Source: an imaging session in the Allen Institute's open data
# A mouse that answers with its feet, and the cortical area that registers both the change and the stop

This mouse was trained to lick when a picture changed, and by that measure it did poorly: it caught 120 of 279 changes. The running wheel tells a different story. The animal stopped dead about 0.2 s before licking, and early in the session it stopped for nine out of ten changes that it met at a run, including many scored as misses.

That habit separates seeing a change, acting on it and being rewarded for it. Of four visual areas recorded together, the anteromedial area (AM) stood out on the first two. Its tissue barely responded to a repeated picture but responded strongly to a changed one, and four of its neurons carried about half of the change signal readable from all the cell bodies. Other AM neurons fired when the animal paused or set off again, even in front of a blank screen.

## The circuit and the experiment

Primary visual cortex (V1) feeds a ring of higher visual areas. The lateromedial area (LM) is usually placed just above V1, the anterolateral area (AL) above that, and AM near the top, bordering parietal cortex. Excitatory neurons in the upper layers carry much of the traffic between them.

The session followed 331 such neurons in one 146-day-old male mouse: 112 in V1, 72 in LM, 98 in AL and 49 in AM. They expressed the calcium indicator GCaMP6f and were imaged about 11 times a second, 175 and 275 µm below the surface. Responses are given as percentage rises in fluorescence. The neuropil, the surrounding mesh of axons, dendrites and out-of-focus cells, gave a second, pooled measure of each area's activity. It was subtracted in full from the cell bodies.

For an hour, one of eight photographs flashed for 0.25 s every 0.75 s, repeating until it was swapped for another. A lick within 0.75 s of the swap earned water, and a premature lick postponed the swap. The mouse knew these pictures from 15 earlier sessions. One thing was new: for the first time, flashes were occasionally left out, 202 in all. Blank screens preceded and followed the task, and a short film closed the session.

The neurons were sparsely active. The median cell produced 0.4 large calcium transients a minute during the task and 0.8 during the film. About half of the cells distinguished among the pictures, many only faintly.

## 1. Many misses were detections

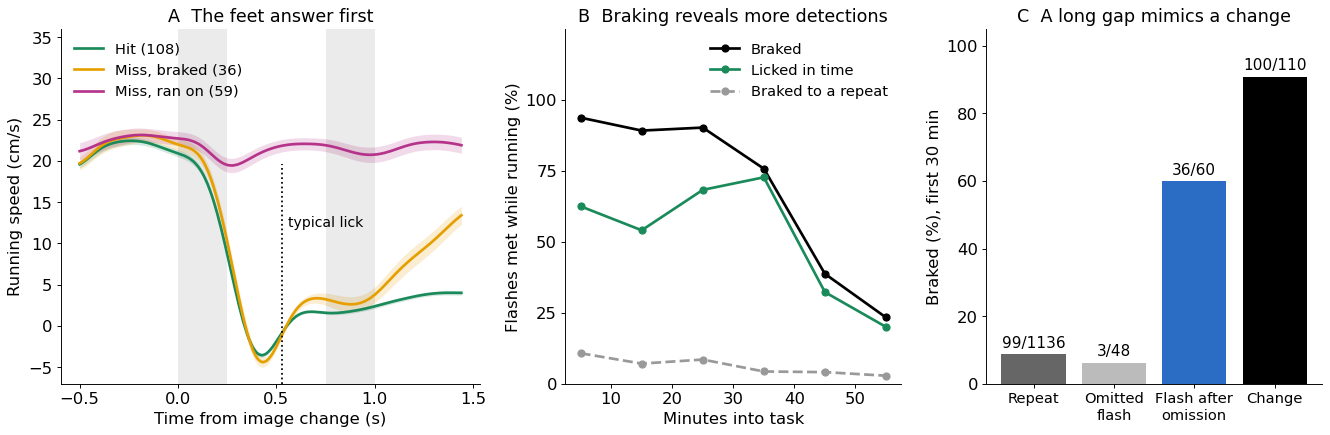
The mouse was running at two-thirds of the flashes, typically at 22 cm/s. On all 108 hits that began at a run it braked, meaning that it lost more than three-quarters of its speed within about half a second. Speed had halved by 0.23 s after the change, whereas the median lick came at 0.53 s (panel A; grey bands mark flashes).

Misses made while running came in two kinds. On 59 of 96 the mouse ran straight on. On 36 it braked just as quickly as on a hit, and 24 of those stops were followed within 1.1 s of the change by a lick that came too late. In the first half hour the running mouse braked for 91% of changes and 9% of repeats, yet earned water on only 62% of those changes (panel B). After 40 minutes it braked for just 31%. The remaining misses, mostly late ones, came when it was not running.

Early misses therefore mostly reflect a slow passage from stopping to licking. Late misses look like lost interest, plausibly from satiety. For the cortex, the informative comparison is between braking and running on.

## 2. Repeated pictures fade on the way to AM

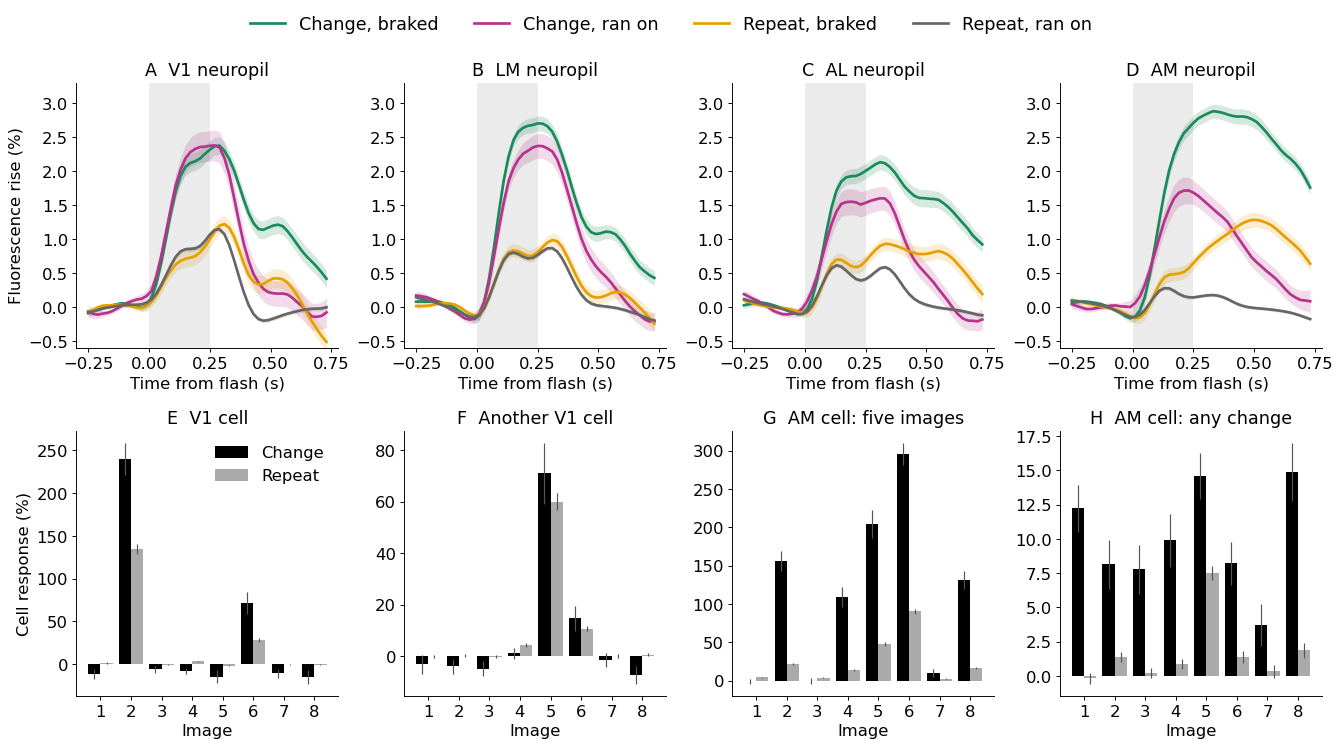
A changed picture raised neuropil fluorescence by a similar amount everywhere, 1.7 to 2.2% on average between 0.1 and 0.45 s. The areas differed in their response to the repeat just before the change: 0.84% in V1, 0.79% in LM, 0.56% in AL and 0.28% in AM. A change thus outweighed a repeat 2.2-fold in V1, 2.7-fold in LM, 3.1-fold in AL and about 7-fold in AM (95% interval, 5 to 13). AM made changes conspicuous mainly by responding so little to repeats. Only the step to AM is secure: measured against moments when the flash was left out, the ratio was 2.2 to 2.5 in the other three areas and 4.6 in AM.

The extra response reached half its height 0.09 to 0.13 s after the change, ahead of most of the braking. AM stood out just as much when the mouse ran on, and on the 150 changes during which the eye stayed still. In V1, LM and AL the change response was 1.5 to 1.8 times as large at 275 µm as at 175 µm. The same was true of AM outside one highly responsive patch around its strongest upper cells. Without that patch, AM's change response was 1.5% and its response to repeats smaller still.

Cell bodies also discounted repeats more beyond V1. Among 80 clearly driven cells, repeats of the preferred picture retained 76% of the first response in V1, 41% in LM, 36% in AL and 32% in AM, although a few strong cells weigh heavily in those averages. The two strongest V1 neurons each favoured one picture and kept reporting it flash after flash (panels E and F).

Only 11 neurons reliably preferred changes to repeats when all pictures were pooled, and nine of them lay in AL or AM. The count is conservative, rising to several dozen if less neuropil is subtracted. Two AM cells were exceptional. One answered five of the eight pictures with rises of about 110 to 295% when they first appeared, then fell to less than a third of that on repeats (panel G). The other was weaker but more general. It rose by 4 to 15% for a change to any of the eight pictures, and repeats of only one picture drove it well (panel H). It still signalled changes that the mouse ran through, at a little under half the strength.

The probable mechanism is adaptation that accumulates from stage to stage. Synapses carrying the current picture weaken with use, while those carrying other pictures stay fresh. A cell that pools many such inputs becomes a general change detector without comparing anything explicitly. Hu and colleagues (2021) showed that a model with depressing synapses reproduces both neural responses and errors in this task. That these two AM cells are wired this way is a guess.

## 3. AM follows the brake more than V1 and LM do

The V1 response to a change was nearly the same whether the mouse braked or ran on, 2.0% against 1.8%. In AM it was 2.6% against 1.5% (panels A and D above). Running on was commonest late in the session, and time explains part of this gap. With time, picture, running speed and pupil size accounted for, braking still added 0.69 percentage points in AM (p = 0.006). It added no detectable amount in V1 (0.08), LM (−0.02) or AL (0.18). AL joined in later, gaining 0.9 points between 0.45 and 0.75 s, when AM gained 1.6. Sideways movement of the brain did not explain the AM effect, though movement in depth could not be measured.

AM did not respond more on hits than on braked misses (2.5% against 2.9%). Its activity tracked the action, whatever the trial's score.

It is tempting to conclude that a strong AM response makes the mouse brake, but one result argues for caution. When the mouse braked by mistake at a repeat, AM gained almost the same amount, 0.59 points, in a slow wave that peaked around 0.5 s, after the stop. Before 0.2 s, the difference between braking and running on was only marginal. Not every stop produced the wave. Away from changes, AM rose by 1.1% at sharp stops to lick and by only 0.1% at the gentler stops without licking. Nor was it exclusive to AM: 19 stops to lick at the blank screen raised all four areas by 0.9 to 1.5%.

The simplest account is that AM adds a fast visual change signal to a slower signal about braking to lick. Mouse parietal cortex is known to depend on task engagement and choice far more than V1 does (Pho and colleagues, 2018). Neighbouring AM may share that tendency, but a signal that follows a movement need not play any part in the decision.

## 4. One neuron reports a change about as well as 160 random ones

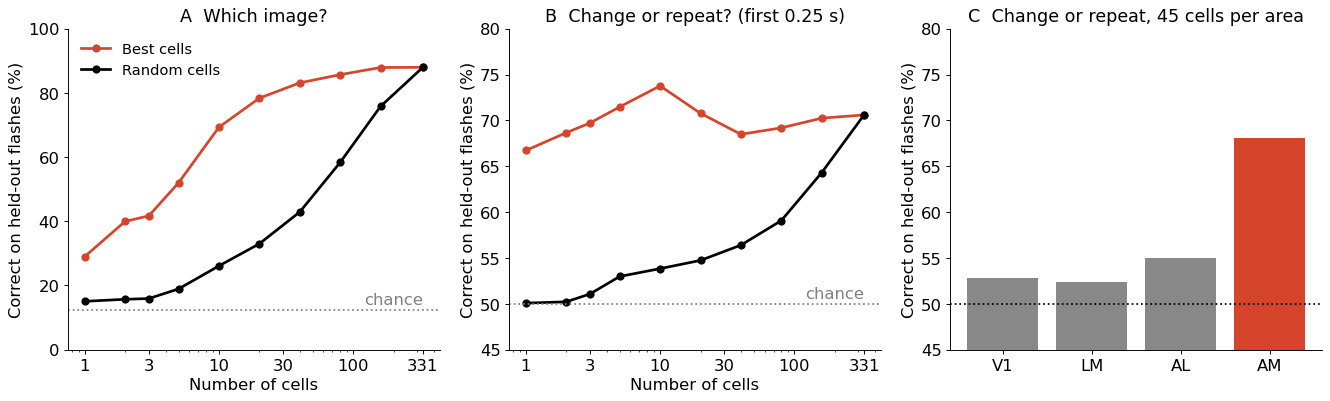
The whole population identified the picture on 88% of held-out flashes, against a chance level of 12.5%. Fluorescence lingering from earlier repeats helped; the rise at a single flash gave about 60%. The information was unevenly spread. The best ten cells reached 69%, a level that took between 80 and 160 randomly chosen cells (panel A).

Information about change was more concentrated still. Within the first 0.25 s, the single best neuron told a change from the preceding repeat 67% of the time, where chance is 50%. A random 160 cells managed 64%, the best ten 74%, and all 331 together 71% (panel B). Groups of 45 cells scored 53% in V1, 52% in LM, 55% in AL and 68% in AM (panel C). Without its four change-preferring cells, AM fell to 54%, within the range of chance, and the whole population to 58%. AM's advantage rests on very few neurons, and another patch of AM might have lacked them.

AM had not traded away the picture's identity to signal change. Its 45-cell groups also named the picture best, at 65% against 36 to 44% elsewhere. AM cells were about twice as active as the rest and somewhat less noisy, which probably helped on both counts.

Nor was the change signal absent from earlier areas: the neuropil of V1 alone scored 66% and that of LM 73%. The signal there is probably spread thinly over many cells, each responding to its own picture, while some AM cells gather it into a form that one neuron can convey.

## 5. A missing flash makes the next one look new

The first omissions of this animal's training offer a test of how it detects change. A circuit that compares each moment with a prediction should react to the missing flash. A circuit that relies on adaptation should react to the next flash, because its synapses have had 1.25 s to recover instead of 0.5 s.

The mouse behaved in the second way (first figure, panel C). In the first half hour it braked at 3 of 48 omissions, no more often than at ordinary repeats. It braked at 36 of 60 flashes that followed an omission, although the picture was unchanged and such flashes were never rewarded. The error was present from the first minutes. Hu and colleagues described the same bias in licking.

The strongest AM neuron ranked these events as the mouse did. Averaged over all pictures, it rose by 25% for a repeat, 54% after an omission and 113% for a change. AM neuropil showed the same order even when the mouse ran on, at 0.2%, 0.8% and 1.5%. Much of that middle value reflects fluorescence having sunk during the long gap; measured from the level before the omission, it was only about 0.3%, barely above a repeat. Partial recovery from adaptation is thus a likely, though unproven, source of the false alarms.

## 6. Gap cells climb between pictures, mostly during running

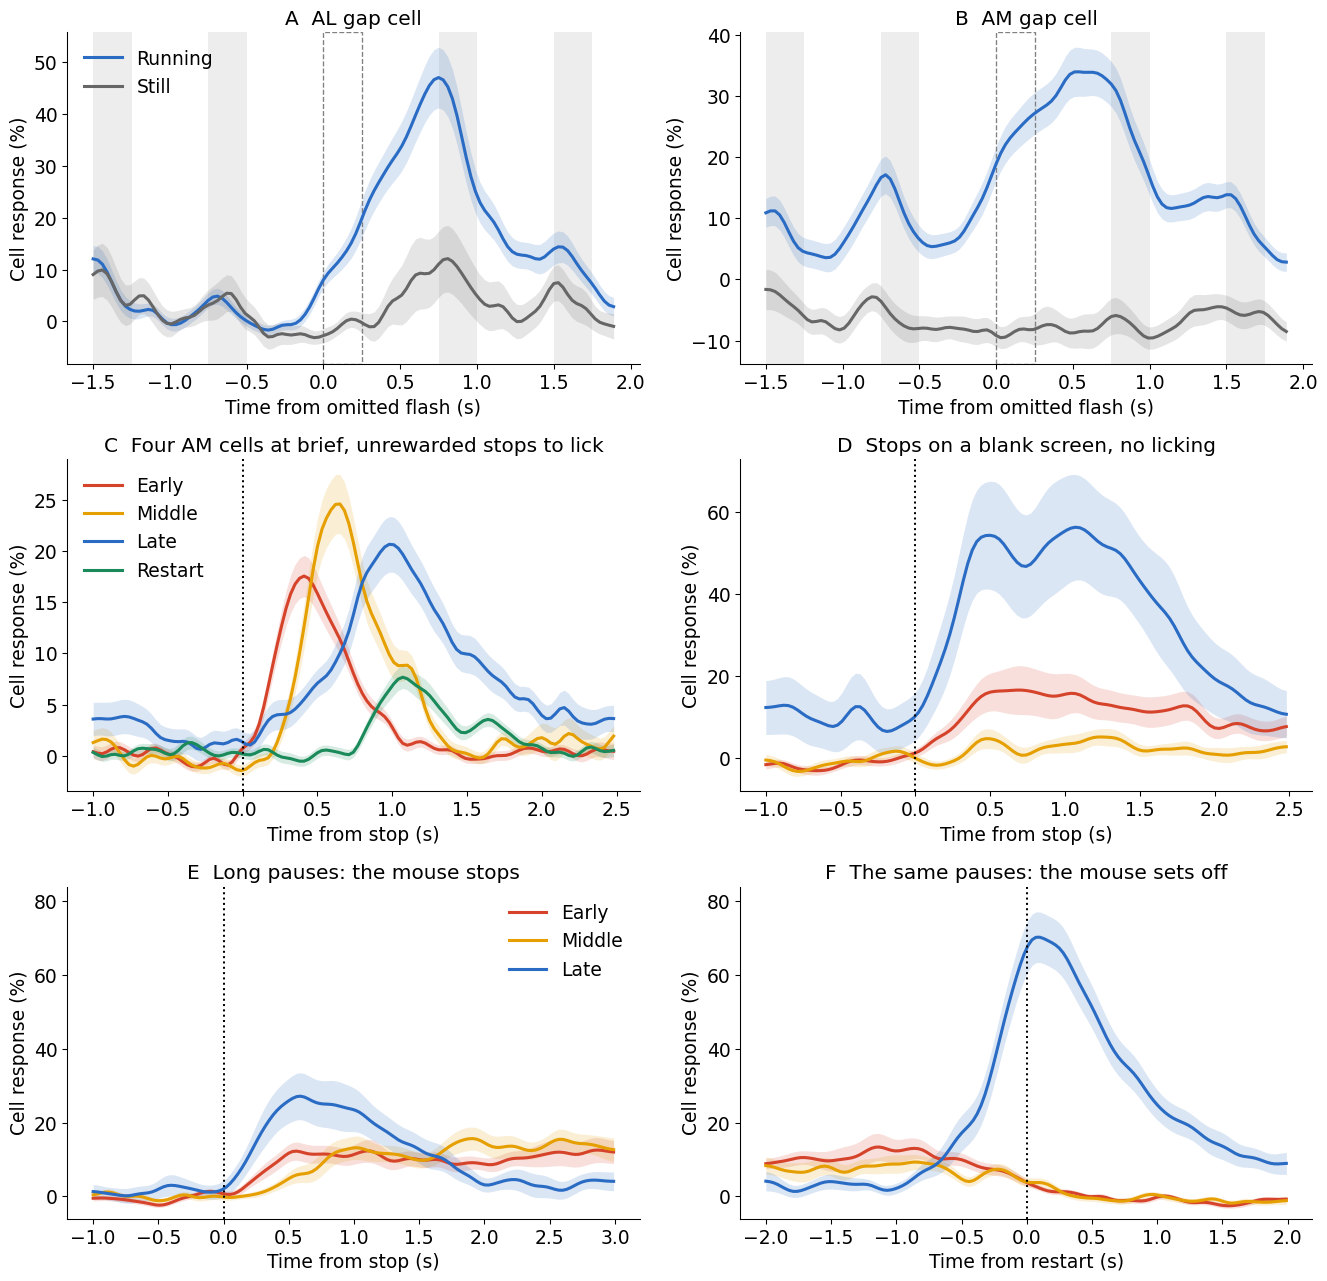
Eleven neurons, 3% of the total and spread over all four areas, became more active during omissions. They did not appear to signal surprise. Ten of them also climbed during ordinary grey gaps and were cut off by each flash. When a flash failed to come, the climb simply continued, at the same average slope just after the expected moment as just before it (panels A and B; the dashed box marks the missing flash).

Locomotion gated four of the five clearest gap cells. One in AL averaged 38% during omissions when the mouse ran and 6% when it stood still. One in AM averaged 33% during running and sat below its usual baseline at rest. These differences survived allowance for time in the session.

Two gap cells in V1 were of another kind. Each climbed after one particular picture, rising by 21% or 39% during omissions that followed it and by 7% at most after the others. They favoured the same pictures in ordinary gaps, which suggests a rebound from the picture just seen.

Electrical recordings in this task also show uninterrupted ramps in visual cortex, with no response locked to the omission (Nitzan and Buzsáki, 2025). Inhibitory VIP interneurons ramp during omissions too (Garrett and colleagues, 2020), and they are known to be excited by running and to release excitatory cells from inhibition. A reasonable guess is that the running-gated cells are the beneficiaries of that release, until the next picture shuts them down.

## 7. AM cells mark the pause and the restart

Sixteen neurons fired after stops that were unrelated to any picture change. Thirteen lay in AL or AM, making up 9% of the cells there against 2% in V1 and LM (p = 0.003).

The three strongest were all in AM. When the mouse stopped to lick and got nothing, they peaked in turn at 0.4, 0.6 and 1.0 s after the stop, at about 20 to 25% (panel C). The order held in separate halves of the stops. It is an order of averages, since each cell fired on only about 35 to 38% of stops.

These cells needed neither water, licking nor a picture. All three responded at 24 lick-free stops in front of the blank screen, although the middle cell did so weakly and the neat sequence was lost (panel D). They responded about equally with and without large eye movements. Their large, slowly decaying transients and differing delays are hard to attribute to a jolt of the brain.

The sequence largely reflects how brief the unrewarded stops were. In 62 lick-free pauses lasting more than 3 s, the early and middle cells stayed active, at about 12% on average, and fell silent when running resumed (panels E and F). The late cell rose by 20% after the stop, subsided, and then rose by 58% as the mouse set off. Two of the cells thus report standing still, and the third mainly reports getting under way.

A fourth AM neuron looked at first like a disappointment detector. It fired 1.1 s after unrewarded stops and stayed quiet at that time after rewarded ones. But the mouse set off again after 0.7 s when it got nothing and after 2.5 s when it drank. The cell fired as running resumed, including after stops with no lick at all, so it is better described as a restart cell.

Such cells probably receive motor or postural signals. An analysis built only on hits and misses could easily mistake them for reward and error neurons.

## 8. The mouse lost interest with a wide pupil

Disengagement is often pictured as drowsiness, with a small pupil and a still body. This mouse did rest more, standing still for 31% of the last ten minutes against 6% of the first thirty. But it still ran for more than half of that time, and its pupil during running was 7 to 14% wider than before, depending on the axis measured, though eye tracking was noisier by then. Once time in the session was accounted for, pupil size did not predict whether it would brake for a change.

On a scale of seconds the pupil followed the legs. It narrowed by 3% after rewarded stops and by 5% after long stops with no licking, so the narrowing needed no reward.

The cortex meanwhile kept seeing, best of all during running, which is known to strengthen visual responses. The population named the new picture on 85% of the changes that the mouse ran through, compared with 67% of hits. It managed only 54% on misses made when the mouse was not running, which were nearly half of the late ones. The run-through failures, at least, were not caused by losing the picture in these areas. What probably weakened was the link from a change signal to the brake.

## What this session supports

In this one mouse, repeated pictures were discounted far more in AM than in V1, leaving changes, and to a lesser degree flashes after a long gap, standing out. AM also carried the animal's stops and starts. Each area was sampled at a single location, however, and the AM results rest on 49 cells. Whether AM helps to trigger the brake or only hears about it would take an experiment that silences it during the first fifth of a second after a change.

